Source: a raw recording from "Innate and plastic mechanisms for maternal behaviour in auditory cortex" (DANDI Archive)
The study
Mouse pups away from the nest emit ultrasonic distress calls, and virgin females can learn to retrieve them while co-housed with a mother and litter. The authors imaged calcium in excitatory or inhibitory neurons of female auditory cortex during tones, recorded pup calls and calls morphed faster or slower, to ask how much sensitivity to calls is innate and how experience with pups and oxytocin shape it.

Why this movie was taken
It is one of many recordings, not chosen for what it shows. Mouse NV32 (C57BL/6), a co-housed virgin tested for retrieval every 12 hours, was imaged at baseline, first retrieval and later; this is the first-retrieval stage. One grey panel shows in vivo two-photon imaging of a calcium indicator (type not recorded) in excitatory neurons; a cell brightens as calcium rises with firing. Pup calls were played; sound times are not stored. The session label lists j1a, j3a and j83a; the notes class the first two as non-prototypical and do not list j83a. The clip has 230 frames, 0.256 s apart, over 58.62 s (raw frames 376-609 of 1220). A 5-frame running mean (1.3 s) and smoothing blur brief events; fine flickering grain is photon noise. Contrast is fixed; motion and bleaching are uncorrected. Scale is unknown; the picture may be rotated or mirrored.

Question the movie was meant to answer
Do excitatory neurons in this field change brightness while pup calls are played, and if so which ones and when?

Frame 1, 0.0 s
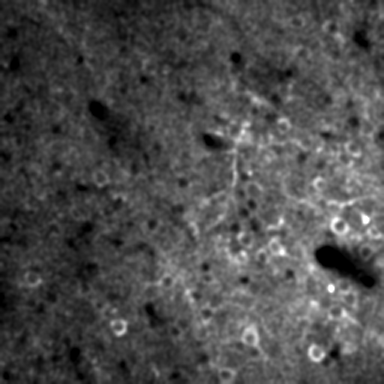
Excitatory neurons of auditory cortex lie here in a mesh of dendrites and axons, their neuropil, which gives the grey background. Many cell bodies appear as rings because the indicator fills the cytoplasm but is largely kept out of the nucleus. Dendrites run between them, including a long branching one in the middle of the field. Blood vessels exclude the indicator, most clearly the thick dark one among the bright cells; the small dark spots are probably capillaries in cross-section or unlabelled cells.

When synaptic input drives such a neuron to spike, calcium enters through voltage-gated channels and is cleared over hundreds of milliseconds or longer, so a burst should appear as a rise and slower decay. Pup calls reach these cells through the ascending auditory pathway and thalamus, with local inhibition and, in other work, oxytocin shaping the response. The experiment asks which neurons respond in a virgin female that has just begun retrieving.

At this moment a few somata stand out, notably a ring and a compact filled body near the large vessel, while most cells barely exceed the neuropil. One frame cannot separate firing from high indicator expression; the filled bodies could be unhealthy, overexpressing cells or cut processes. Only change over time can show activity.

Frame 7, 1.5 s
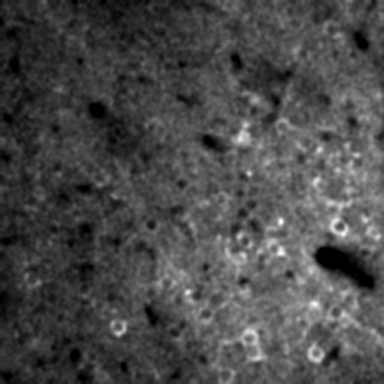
Calcium is already falling in some structures while it rises in others, so several neurons in this field are active at different times. The long mid-field dendrite is brightest near 0.5 s and has mostly dimmed by 1.5 s, whereas the filled soma at its upper end peaks later, near 1.0 s, and is still bright. A spike burst invading the dendrites would do this. In layer 5 neurons, too, calcium rises and decays more slowly in the soma than in the dendrites (PMC6974354).

The two compact bodies flanking the large vessel start bright and fall together, as expected while calcium from an earlier burst is cleared. Just below the pear-shaped soma a second soma emerges from the background after about 0.8 s, probably as it begins to fire.

A change of depth could also swap structures in and out of the plane, but it should alter cells everywhere at once. Here the other rings, the vessels and the unlabelled gaps keep their pattern, and the tissue moves sideways by well under a tenth of a soma's width. A very small axial movement cannot be excluded. No call response can be assigned, because sound times are missing.

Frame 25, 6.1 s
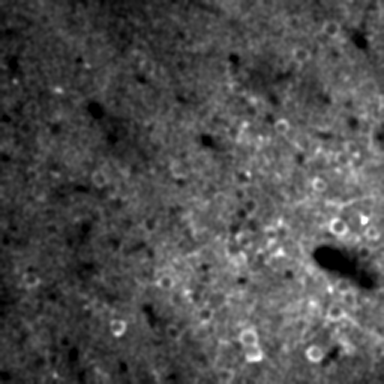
Three separate sources now show calcium rising and falling on their own schedules. The lower soma of the touching pair is the clearest: it brightens three times, near 1.8, 3.7 and 5.9 s, the last rise about twice the others, while the pear-shaped soma touching it changes much less. Repeated spike bursts in one neuron explain this best, since a new slice through the tissue should change both touching cells.

The two compact bodies flanking the large vessel brighten together from about 3.2 s, dim together by 5.4 s and are rising again at 6.1 s. Their shared timing suggests that they are parts of one cell, perhaps two cuts through its dendrites, or two tightly coupled neurons. Meanwhile the mid-field soma loses its remaining signal gradually, reaching its dim state by about 3.6 s, as calcium clearance would predict.

The tissue moves sideways by about a tenth of a soma's width near 5 s, but the vessels and unlabelled gaps keep their arrangement throughout. Because the sources follow different time courses in an otherwise stable field, activity fits better than movement in depth. Without sound times, none can be called a response to pup calls.

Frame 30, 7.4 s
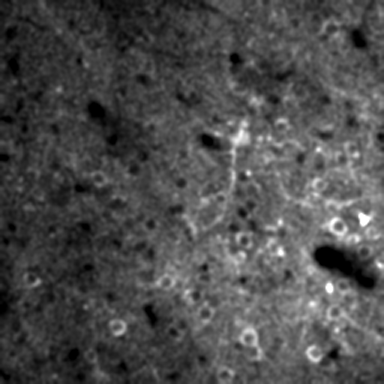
The mid-field neuron fires, and calcium rises through its soma and dendrites at nearly the same moment. Its filled, roughly triangular soma and the dendrite running from it both pass half their final brightness near 6.5 s and peak at 7.2-7.4 s, with the dendrite branching at its far end. This is the neuron whose dendrite and soma were bright at the start. Spikes spreading back into the dendrites, or dendritic input strong enough to drive the soma, could produce such a whole-cell signal.

About half a second earlier the compact bodies flanking the large vessel begin a larger joint rise, and several smaller spots in a line with them brighten at the same time. They are probably cuts through one dendritic arbor crossing the plane; in layer 5 neurons of visual cortex, branches of the same tuft light almost identically (PMC6974354).

The lower soma of the touching pair falls over this same interval and is near its resting level by about 7.4 s, which fits clearance after its burst. Vessels and most rings stay put, so opposite changes in different cells are better explained by separate firing than by a shared change of depth. No call response can be identified.

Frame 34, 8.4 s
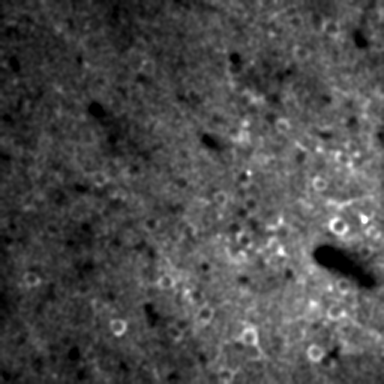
Calcium is now being cleared from the active cells, fastest from the thin dendrite. The mid-field neuron's dendrite drops from its peak to almost nothing by 8.2-8.4 s, while its soma has lost only about half of its rise and remains as a dim patch. A dendrite has more membrane for its volume than a soma, so pumps empty it sooner; this difference is what a decaying burst should look like.

The compact bodies flanking the large vessel also fade, but more slowly than the dendrite, each still well above rest at 8.4 s. If the whole plane had shifted, these structures would be expected to change together, and the vessels and unlabelled gaps should rearrange, which they do not. The bright ring beside the large vessel persists unchanged.

The touching pair's lower soma has returned to its resting level and shows no new rise, so its earlier bursts were independent of the compact bodies. A few small points near the upper vessels brighten around 8 s, perhaps other processes becoming active. No call response can be assigned.

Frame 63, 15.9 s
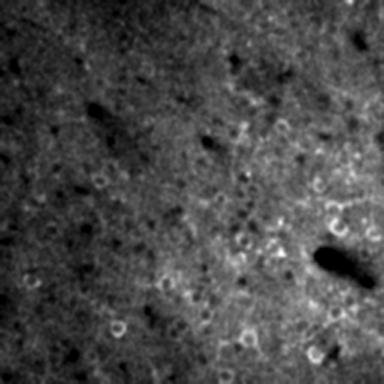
Most neurons are quiet here, and one neuron gives a brief calcium transient. In the sparse, dim region, between two persistently visible rings, a soma stands out as a bright ring around a dark nucleus, rising after 13.3 s, peaking near 14.3-14.6 s and gone by about 15.4 s. Nearby somata and vessels hold still as it appears, so a short burst of spikes is the best explanation. Its apparent duration of about 1.3 s is set largely by the averaging, so the underlying signal lasted well under a second.

The compact body beside the bright ring completes its decline, losing half its peak by 8.6 s and nearly all of it by about 10 s, then stays dim. That gradual return to rest fits calcium clearance after its burst.

From about 14.8 s the tissue does shift slightly, by roughly a tenth of a soma's width, and several rings, including the one beside the large vessel, open into crescents by 15.9 s. This follows the transient's rise, so it cannot have produced it. Without sound times, the transient cannot be linked to a call.

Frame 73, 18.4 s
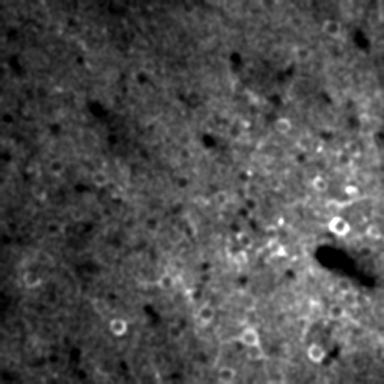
The bright ring beside the large vessel begins to fire. It is steady through 18.2 s and then jumps by 18.4 s, the whole cytoplasmic rim brightening around a nucleus that stays dark, while the adjacent vessel and most neighbouring somata keep their shape. Calcium entering through voltage-gated channels during a burst would do this. The rise has only just begun; a slower decay in the same place would be the test.

A compact body across the dendrite from the bright ring had become active before it. It climbs from about 17 s and is strongly bright by 18.4 s, without a visible dark nucleus. The tissue had settled from its small sideways shift by then, so this slow climb is better read as sustained calcium entry than as a body carried into the plane.

Earlier, the bright ring closes from a crescent into a full ring as that shift reverses, by about 17 s. A thin process below the large vessel is bright near 16 s and dim again by 17.2 s, either from dendritic calcium or from the shift. None of these changes can be tied to a pup call.

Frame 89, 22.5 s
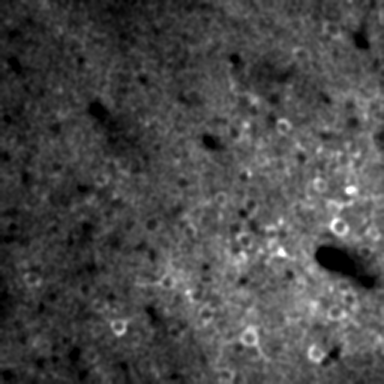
Several excitatory neurons fire within about two seconds of one another, the first clear shared activity in the clip. The bright ring more than doubles its brightness above its surroundings, peaks near 19.5 s, has lost half its rise by 21.4 s and is close to rest at 22.5 s. Its nucleus stays darker throughout, and the dendrite just above it brightens at 18.7-20.0 s. A spike burst followed by calcium clearance explains this best.

Two normally dim bodies in the sparse region rise by 18.7 s, peak at 19.7 s and are mostly gone by 21.2 s. The pear-shaped soma follows, its rim brightening from 19.5 s to a peak at 20.2 s and returning to rest by 21.2 s. The compact body across the dendrite from the bright ring stays high until about 22 s and then starts to fall.

Shared auditory or arousal-related input could recruit them together, though the different onsets and durations also allow coincidence. Vessels and silent somata hold their pattern, so movement does not explain it. A long process passing beside the pear-shaped soma lights from 20.7 to 21.8 s, probably dendritic calcium. Without sound times, none is a demonstrated call response.

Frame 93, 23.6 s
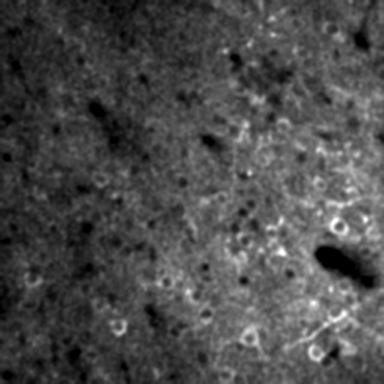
A dendrite becomes active below the large vessel as another cell's calcium is cleared. The long, fairly straight process is invisible at 22.5 s, passes half its final brightness at 23.0 s and is a continuous bright line by 23.6 s, crossing the lower edge of a ring-shaped soma. It lights along its length almost at once, as a dendritic calcium spike or back-propagating burst would do. Whether it belongs to the soma it crosses is unclear. It runs in a different direction from the process that lit beside the pear-shaped soma at 21.2 s, so the two are probably separate dendrites.

The compact body across the dendrite from the bright ring fades over the same second, and small points near the upper vessels brighten. These changes in opposite directions are expected if different cells fire at different times. The vessels, unlabelled gaps and silent rings keep their arrangement, so a change of depth is not needed.

The bright ring has returned to about its resting brightness, with no second transient. No call response can be assigned.

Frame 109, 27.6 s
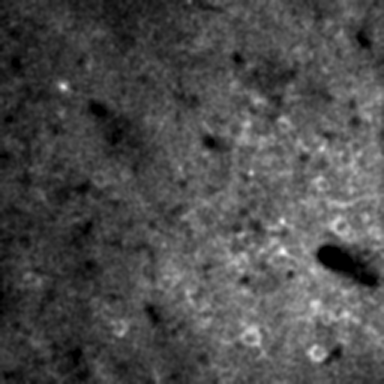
Two dendritic structures fire in turn while the tissue stays at one depth. The long process below the large vessel dims by 24.3 s as the compact bodies on both sides of that vessel rise together, peaking at 24.8 s and losing half their rise by 25.9 s. The process then lights again from 25.3 to 26.6 s. Smaller spots lying in a line with the compact bodies brighten and fade with them, which supports their being cuts through one arbor. Neighbouring rings, the vessel and unlabelled gaps look the same at 24.6 and 26.4 s, so separate bursts in two neurons, repeated in the case of the process, explain the alternation better than the plane moving between them.

Real movement begins only at about 26.9 s. The tissue slides sideways by roughly a sixth of a soma's width by 28 s, and by 27.6 s the bright ring, the pear-shaped soma and many fainter rings lose definition together, partly because the averaging blends displaced frames. A compact spot that brightens in the sparse region at 27.6 s appears during this slide, so calcium and movement cannot yet be separated for it.

The bright ring stays near its resting brightness. No call response can be assigned.

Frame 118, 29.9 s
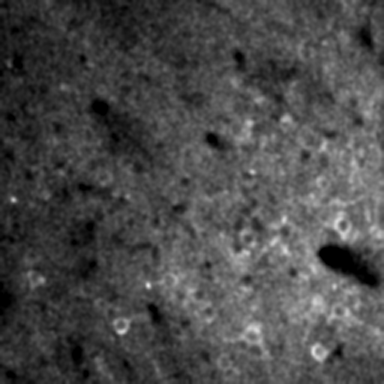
The tissue holds in a displaced position and then slides again, cutting the same neurons at different levels. From 28.2 to 29.2 s it is nearly still, many somata regain sharp rims, and the ring beside the large vessel opens into a broad, bright crescent, perhaps with a touching neighbour now included. By 29.9 s a second slide is under way, that soma has closed into a narrower ring and the dendrite above it has faded. A burst would brighten the rim without opening it, so displacement explains this cell best, although added calcium cannot be excluded.

The compact spot in the sparse region, near the upper dark vessel, peaks at 28.2-28.4 s, has lost half its rise by 29.1 s and is almost gone by 29.7 s. Most of that fading happens while the tissue is nearly still, so a brief calcium transient in a small body or process is plausible, even though its rise coincided with the first slide. Two other puncta then appear elsewhere, as the second slide begins, and those remain ambiguous. No call response can be assigned.

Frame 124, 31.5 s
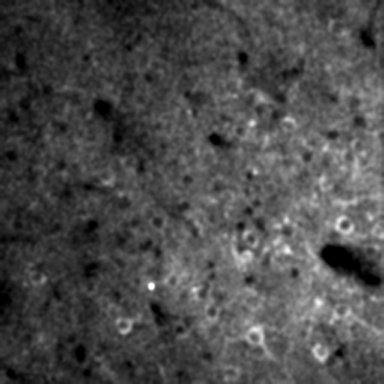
The tissue makes its largest excursion of the clip so far, so most changes here say more about position than about firing. It slides from about 29.7 s and is most displaced, by nearly a third of a soma's width, around 30.7-31.5 s. The pattern of vessels and unlabelled gaps matches its usual arrangement least well near 30.7 s, which implies some change of depth as well as the sideways slide. The bright ring rounds out and unlabelled spots emerge in the middle of the field as sharpness returns by 31.5 s.

During this movement one small structure brightens strongly near the short vessel in the sparse region. It was only a punctum at 29.9 s; it peaks near 31.0 s as a compact, filled body and is still bright at 31.5 s. It shows no dark nucleus and is smaller than the ringed somata, so it may be a process seen end-on. Calcium entry is possible, but because the rise coincides with the slide, a body entering the plane is equally possible. The other punctum, at the far edge of the sparse region, fades by about 30.7 s. No call response can be demonstrated.

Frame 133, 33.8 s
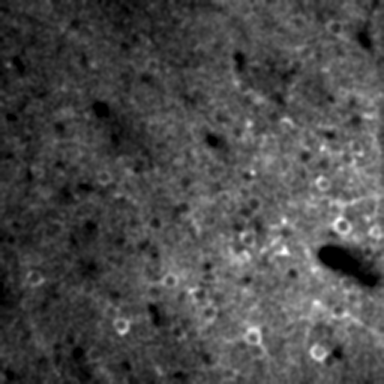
The tissue now drifts back toward its earlier position, and the plane it passes through suggests that the dendrite above the bright ring belongs to that neuron. A short stalk becomes visible by 33.3 s and is clearer at 33.8 s, running from the soma toward the dendrite while the rim changes little. Meanwhile the dim soma beyond the dendrite closes from a partial rim into a full ring by about 32.8 s, another ring sharpens near the short vessel in the sparse region, and the indicator-free vessel in the upper field lengthens. A changing slice explains this mixture better than shared firing, though added calcium remains possible.

The compact filled body near the short vessel dims steadily from 31.0 s, is still bright at 31.7 s and is gone by 32.3 s. It stayed above half its peak for about 1.8 s, somewhat longer than the averaging alone would give a single flash, and its fall is gradual. A brief calcium transient in a small process therefore remains plausible, but the movement during its rise keeps this uncertain. No call response can be assigned.

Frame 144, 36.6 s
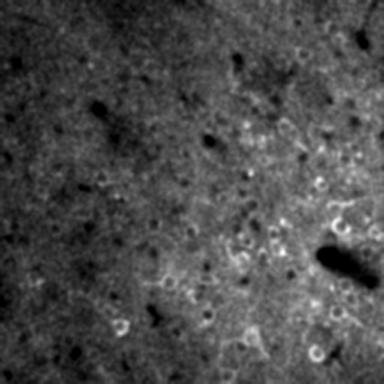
The tissue probably drifts slowly in depth, so neurons are cut through different parts of the cell body rather than firing together. The pear-shaped soma shows this best: its bright rim and dark nucleus give way by 36.1–36.6 s to a dimmer, filled triangle with tapering processes. That is how a cut grazing the cytoplasm and dendrite bases would look, whereas calcium entry should brighten the rim and leave the nucleus dark.

Over the same interval, a soma in the upper field closes from an arc into a faint ring by about 35.3 s, and a short process near it sharpens, perhaps its own dendrite. A thin straight process beyond the bright ring's dendrite appears at 34.3–34.8 s and is gone by about 36.1 s. The indicator-free short vessel becomes notched, and another opens into a branch, supporting a depth change.

The bright ring stays bright, becoming somewhat lopsided but showing no clear transient. No call response can be assigned.

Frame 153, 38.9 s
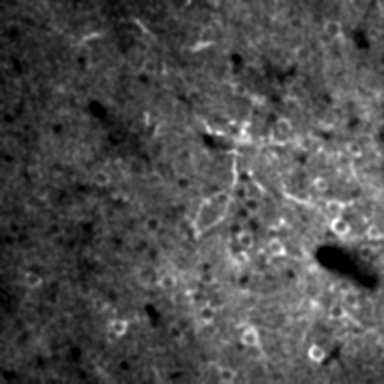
A neuron in the middle of the field fires strongly enough for calcium to fill much of its dendritic tree. The tree passes half its final brightness at about 38.7 s and by 38.9 s shows branches leading away from the soma in several directions, including a loop-like set below and a branch reaching toward the bright ring. The soma beside the mid-field vessel is only starting to brighten, about a quarter of a second behind. This is the same neuron that was active at the start and near 7 s. Strong dendritic input could explain the lead, but dendrites also show calcium sooner than the larger soma.

Separate short processes in the upper field had risen by 38.1 s, more than half a second before. They probably belong to another neuron's dendrites, active just before this one.

The tissue's earlier sideways displacement has recovered by about 37.5 s, and the bright ring, large vessel and unlabelled gaps now hold their pattern. The mid-field vessel's edge changes only where lit dendrites cross it. A brief movement is therefore a weak explanation; a gradual decay, slower in the soma than in the dendrites, would strengthen the case for calcium. Around 38.1 s the pear-shaped soma also regains a ring around a dark nucleus as the tissue settles. No call response can be assigned.

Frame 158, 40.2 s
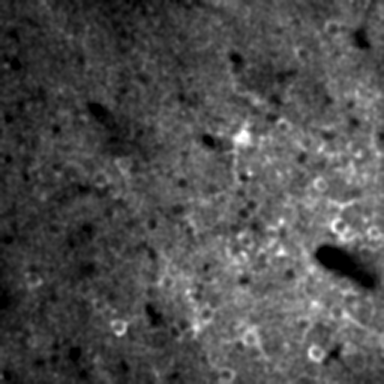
The mid-field neuron's burst passes its peak, and calcium is cleared from its dendrites before its soma. The upper-field processes fade first, losing half their signal by 39.3-39.5 s. The dendrites and loop peak near 39.4 s, lose half their rise by 40.0 s and are nearly gone by 40.2 s, while the soma, a filled triangle, peaks at 39.9 s and is still strong at 40.2 s. A soma fills and empties more slowly than thin dendrites, as reported in layer 5 neurons (PMC6974354), so this order is what one firing cell should show.

The dendritic signal looks about as long as the 1.3 s averaging window, which means that the real event was well under a second, not that it was movement. Its rise and fall are spread over several frames, and the vessels and rings outside the tree stay as they were. The soma shows no dark nucleus; a cut grazing strongly labelled cytoplasm is probable, without any change of plane.

A small filled body in the lower field begins a rise of its own after about 39.4 s, while the bright ring stays steady. No call response can be assigned.

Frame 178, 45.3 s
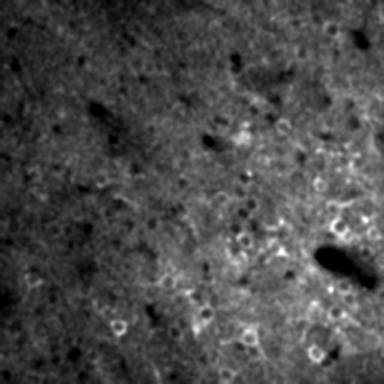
The mid-field neuron fires a second time before its soma has fully recovered. Its soma is still above rest at 42.0 s, rises again to a peak at 43.5 s and then decays over the next two seconds; its dendrites rise at about 42.3 s, are brightest near 43 s and have lost half their rise by 43.7 s. Short upper-field processes light before it, passing half-peak at 41.2 s, about a second ahead. The same order occurred from 38.0 to 40.2 s, so one dendritic arbor may receive input shortly before this neuron, or the two may be driven in sequence. The upper processes were dark when the mid-field neuron fired near 7 s, so the two are not simply exposed together.

Other cells join in. In the sparse region a filled triangular soma with a process below it is bright from 40.8 to 42.2 s, consistent with a brief burst. In the lower field a compact filled body stays high from about 40.1 s, with peaks near 41.2 and 43.5 s, and is still raised at 45.1 s, which suggests sustained firing. By 45.3 s the compact bodies flanking the large vessel are rising again.

The bright ring stays steady and the vessels hold their pattern. The field is clearly active, but no call response can be assigned.

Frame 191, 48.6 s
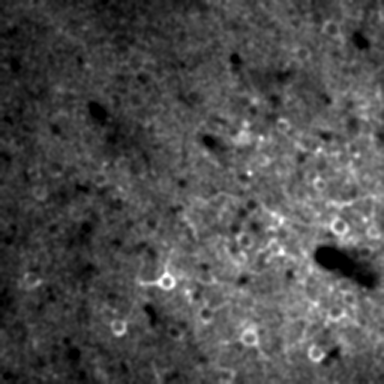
Two neurons fire at the same moment, one of them giving the clearest ring-shaped transient in the clip so far. The neuron below mid-field sits as a dim ring through 48.1 s, starts to rise at 48.4 s and is sharply bright by 48.6 s around a nucleus that stays dark, with two dendrites lighting from it. Calcium entering through voltage-gated channels during a burst, with spikes backpropagating into the dendrites, would do this. A second soma with processes, on the far side of the cluster of dark spots toward the large vessel, begins to rise in the same frame. Such exact timing suggests shared input, although once is not enough to show it.

Other activity precedes them. The compact bodies flanking the large vessel peak together at 46.3 s and fall by about half at 47.7 s, and the mid-field neuron's soma and dendrite make a smaller third rise near 47 s. The lower-field body finally returns to rest by about 48 s.

The vessels, unlabelled gaps and silent somata keep their places, so movement does not explain these changes. Signal outlasting the average and then decaying would confirm calcium. Without sound times, it cannot be tied to a call.

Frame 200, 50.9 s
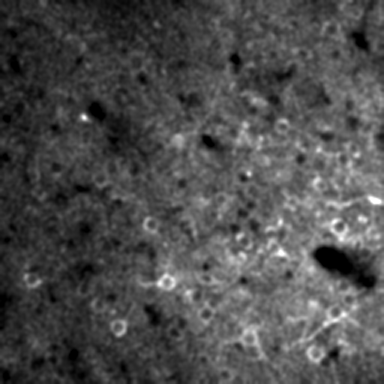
The neuron below mid-field passes the calcium test, and several more cells become active after it. Its rim and dendrites peak at 49.2-49.4 s, drop quickly by 49.9 s, and the soma then holds at roughly half its rise through 50.9 s. A spike burst followed by a weaker second burst would explain this shoulder better than a single smooth decay. Its nucleus stays darker and the soma keeps its place. The second neuron that began to rise with it peaks at 49.4 s too, but falls without a shoulder and is nearly at rest by 50.7 s.

A close neighbour then fires. Around a dark spot already present at 48.6 s, a rim emerges by 49.4-49.7 s and is clear from 50.2 s onward. That spot was its nucleus, so some of the small dark spots in this tissue are nuclei of dim neurons.

From about 50.2 s a filled soma beside the mid-field vessel, a body at the far end of the dendrite above the bright ring and the long process below the large vessel also brighten, followed at 50.4 s by a punctum beside the upper vessel of the sparse region. The mid-field soma meanwhile fades gradually. Vessels and silent rings hold still, so a spell of distributed firing fits best. Nothing here can be tied to a call.

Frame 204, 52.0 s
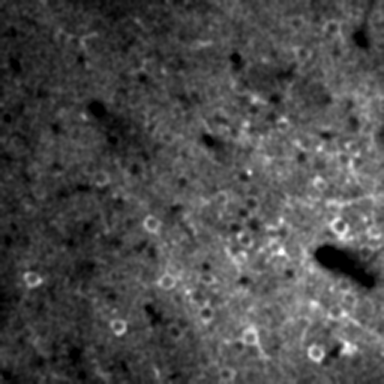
Calcium is being cleared from the neuron below mid-field while other cells stay active. Its rim holds until 51.2 s, then falls through 51.5-51.7 s and by 52.0 s has lost about two-thirds of that remaining signal, leaving a thin ring around the same dark nucleus as its side dendrite disappears. The soma keeps its place and the surrounding tissue does not move, so the whole rise, shoulder and fall are best explained by bursts of spikes and pumping of calcium out of the cytoplasm. The averaging smooths the last step, so it gives no exact clearance rate.

Its neighbour, by contrast, keeps a bright rim throughout. In the sparse region an edge-lying ring that is usually faint strengthens to its brightest at 52.0 s, and a clump beside the dark vessel at the lower edge rises steeply. Upper-field processes brighten again, this time without the mid-field neuron, so the two need not fire together.

The filled body at the end of the dendrite above the bright ring, the long process below the large vessel and the punctum in the sparse region all dim, each at its own pace, as separate transients should. The bright ring stays steady. No call response can be assigned.

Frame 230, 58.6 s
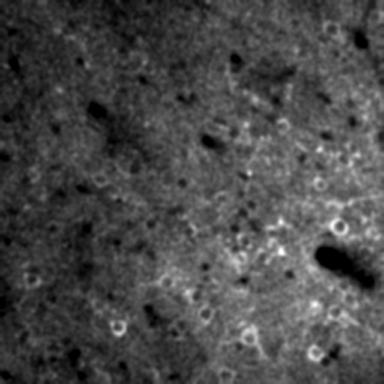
Activity subsides after one last burst in the compact bodies flanking the large vessel. They rise together from about 53 s, shine far above everything else at 54.3 s, lose half their rise by 55.2 s and are nearly gone by 56.3 s, and the smaller spots in line with them do the same. They have behaved as a unit in every earlier episode, while the surrounding rings and vessels stayed still. Calcium spikes spreading through one dendritic arbor, cut several times by the plane, are therefore the most likely cause; closely coupled separate cells are less likely.

Calcium also falls in cells that had been firing. The neighbour of the neuron below mid-field and the ring in the sparse region weaken between 52.2 and 53.0 s, and the neighbour reaches rest by about 54 s, while their dark nuclei keep their places and a nearby ring stays bright. The neuron below mid-field itself is back to its pre-burst brightness by about 53 s. The clump beside the lower vessel fades more slowly, over about four seconds.

Thereafter most somata are quiet. The neuron below mid-field, at 48.4-53 s, remains the best ring-shaped transient; no demonstrated call response exists in this clip.

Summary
Excitatory auditory cortex neurons fire when thalamic and local input drives them. Calcium then enters the cytoplasm, brightening a rim around the dark nucleus, and is cleared more slowly. Most neurons here stayed near rest, but a sparse set produced repeated calcium transients in a largely stable field. The mid-field neuron lit its soma and branching dendrites near 0.5-1, 7, 39-40 and 43 s, with a weaker rise near 47 s; its dendrites emptied before its soma each time. Compact bodies beside the large vessel rose and fell together five times: bright at the start, then peaking near 4, 7, 25, 46 and 54 s.

Several ring-shaped somata also fired: one at 14.3-14.6 s, the bright ring from 18.4 s with a peak at 19.5 s, the pear-shaped soma at 20.2 s, and a neuron below mid-field that rose at 48.4 s, peaked at 49.2-49.4 s, held a shoulder to 51.2 s and reached rest by about 53 s. The tissue truly moved mainly between 27 and 37 s, by up to about a third of a soma's width.

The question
The movie answers the first part: excitatory neurons in this field do change brightness while calls are being played, and many can be named and timed. The clearest are the mid-field neuron, the bright ring at 18.4-21.4 s, the neuron below mid-field at 48.4-53 s with a second soma rising in the same frame, its neighbour at 49.4-54 s, and the lower soma of the touching pair near 1.8, 3.7 and 5.9 s. Outside the moving period, vessels and silent cells kept their pattern during these events, so movement in depth does not explain them, although very small axial shifts cannot be excluded. Changes between 27 and 37 s remain ambiguous.

Whether any neuron responded to pup calls is not answered, because sound times are missing; spontaneous or arousal-related firing would look the same. Steady brightness does not prove silence either: averaging blurs small events, and in visual cortex fewer than a tenth of isolated single spikes were detectable by such imaging (PMC8060029). Stimulus times and repeated trials are needed.

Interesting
1. The compact bodies beside the large vessel, and smaller spots in line with them, flashed almost identically, and did so together in another recording of the same field. They are probably cuts through one dendritic arbor, since branches of one tuft are highly correlated in layer 5 neurons (PMC6974354). Shared timing is fairly certain, common origin moderately so. A z-stack tracing the spots would test it.

2. Firing was clustered: the bright ring, two sparse-region bodies and the pear-shaped soma peaked within about a second at 19.5-20.2 s, and two separate somata rose in the same frame at 48.4 s. Shared auditory or arousal input is possible, chance also. Confidence is low to moderate. Sound times, pupil and running records, and repeated trials would test it.

3. Upper-field processes lit about half a second to a second before the mid-field neuron at 38-40 and again at 41-43 s, yet each also fired alone, the mid-field neuron near 7 s and the processes near 52 s. This could be ordered drive or coincidence. The order is certain for these two episodes; its cause is a guess. Faster, unaveraged imaging with single-cell photostimulation would test it.

